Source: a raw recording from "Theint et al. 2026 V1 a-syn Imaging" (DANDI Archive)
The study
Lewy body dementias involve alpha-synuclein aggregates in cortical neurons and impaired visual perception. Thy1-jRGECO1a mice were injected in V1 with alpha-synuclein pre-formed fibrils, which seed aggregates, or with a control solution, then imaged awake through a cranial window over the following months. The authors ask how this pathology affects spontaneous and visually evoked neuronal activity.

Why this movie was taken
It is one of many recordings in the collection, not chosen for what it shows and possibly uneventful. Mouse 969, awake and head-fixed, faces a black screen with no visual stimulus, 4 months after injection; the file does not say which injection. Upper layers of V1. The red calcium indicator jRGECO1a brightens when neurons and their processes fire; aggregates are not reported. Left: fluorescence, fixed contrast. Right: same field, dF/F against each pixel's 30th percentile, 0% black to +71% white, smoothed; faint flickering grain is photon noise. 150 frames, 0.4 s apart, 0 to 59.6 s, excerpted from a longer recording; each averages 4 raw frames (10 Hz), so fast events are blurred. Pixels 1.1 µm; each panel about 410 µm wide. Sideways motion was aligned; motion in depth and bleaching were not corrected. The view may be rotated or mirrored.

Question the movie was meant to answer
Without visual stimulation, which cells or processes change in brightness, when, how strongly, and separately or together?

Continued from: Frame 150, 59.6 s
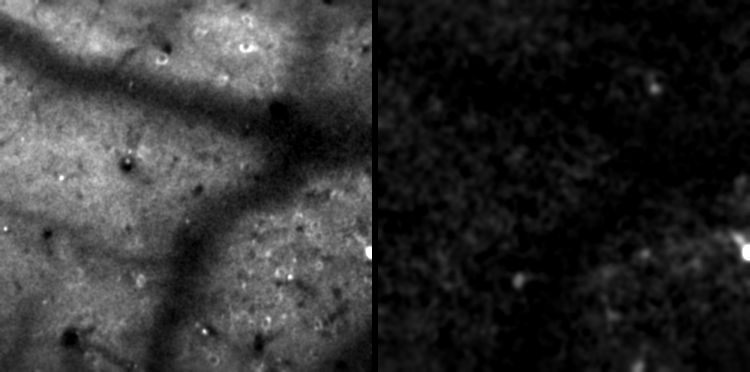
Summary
In upper-layer V1, spikes open calcium channels in pyramidal neurons, and jRGECO1a brightens until that calcium is cleared. With the screen black, scattered somata brightened for about one to two seconds, mostly in turn and mostly in the cell-rich patch below the vessel fork. About 50 strong pulses shared one shape: up within one or two steps, then down to 57% of peak after 0.4 s and 30% after 0.8 s, as calcium clearance predicts. Clear bursts include a deep patch soma (22.4 to 24.4 s, at the ceiling 22.8 to 23.6 s), a soma below the fork (54.4 to 56.4 s, peak 55.6 s) and a ring cell beyond the upper vessel (56.4 to about 57.2 s). A source at the field's edge fired in repeated bouts with abrupt starts and gradual decays.

The neuropil brightened widely at 1.6, 4.0, 17.2, 22.0, 55.6 and, weakly, 59.2 s. The largest, at 17.2 s, gained 14 to 18% and roughly halved with each 0.4 s step. Fixed bright spots did not gain with it, so illumination did not cause it; shared calcium in axons and dendrites is the likelier source. Brain movement contributed at 22.0 and 59.2 s. No progressive change in activity or baseline was evident.

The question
The movie answers this largely for cells and partly for processes. Individual somata clearly changed, several reaching the +71% display ceiling (including 10.0, 22.8, 31.6, 40.0, 44.4, 48.8 and 55.6 s), so their true peaks are unknown. Most brightened separately. One pair, a patch soma and the lower-edge cell about 140 µm apart, brightened together repeatedly (27.6, 28.8, 40.0 and 52.4 s); their correlation of 0.6 exceeded that at any time shift tested, so shared drive is likely but its source is unknown. Processes are less certain: the curved one (0.0, 48.8 s) and the long one (55.6 to 56.0 s) are probably calcium signals, though refocusing of thin structures is not excluded. The neuropil rose modestly together for under a second or so at a time, by 2 to 20% depending on region. The light in vessel shadows rose with it, so it is no control for movement. Without raw 10 Hz frames or a behavioural record, arousal, movement and network activity cannot be separated, and the unknown injection prevents any conclusion about synuclein.

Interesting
1. The cell bodies, and with them most activity, cluster below the fork, whereas the tissue elsewhere is mostly neuropil. The plane may tilt from layer 1 into layer 2, so the activity map would partly reflect anatomy. I am moderately confident; a z-stack measuring depth from the pia would test it.

2. A few compact puncta stay bright in the raw image throughout, with little matching dF/F. One beside the lower-edge cell varied by only 5% while that cell's ring changed several-fold, which shows the cell was firing and not moving through focus. The puncta could be jRGECO1a accumulated in lysosomes, as reported in V1 neurons and in Thy1-jRGECO1a mice (PMC4846379, PMC6181368), or autofluorescent lipofuscin. They are not evidence of synuclein. I am confident of their persistence but not their identity; spectral imaging and lysosomal or phospho-synuclein staining would help.

3. A curved process accompanied the bright edge source at 0.0 and 48.8 s, and a short branch joined it at 59.6 s. These may be dendrites sharing its calcium signal. The source also switched on in the same step as the tissue-wide rises at 17.2 and 59.2 s, but had other bouts without one. Confidence is low to moderate; recentring the field and imaging several depths quickly, while tracking body movement, would test both links.

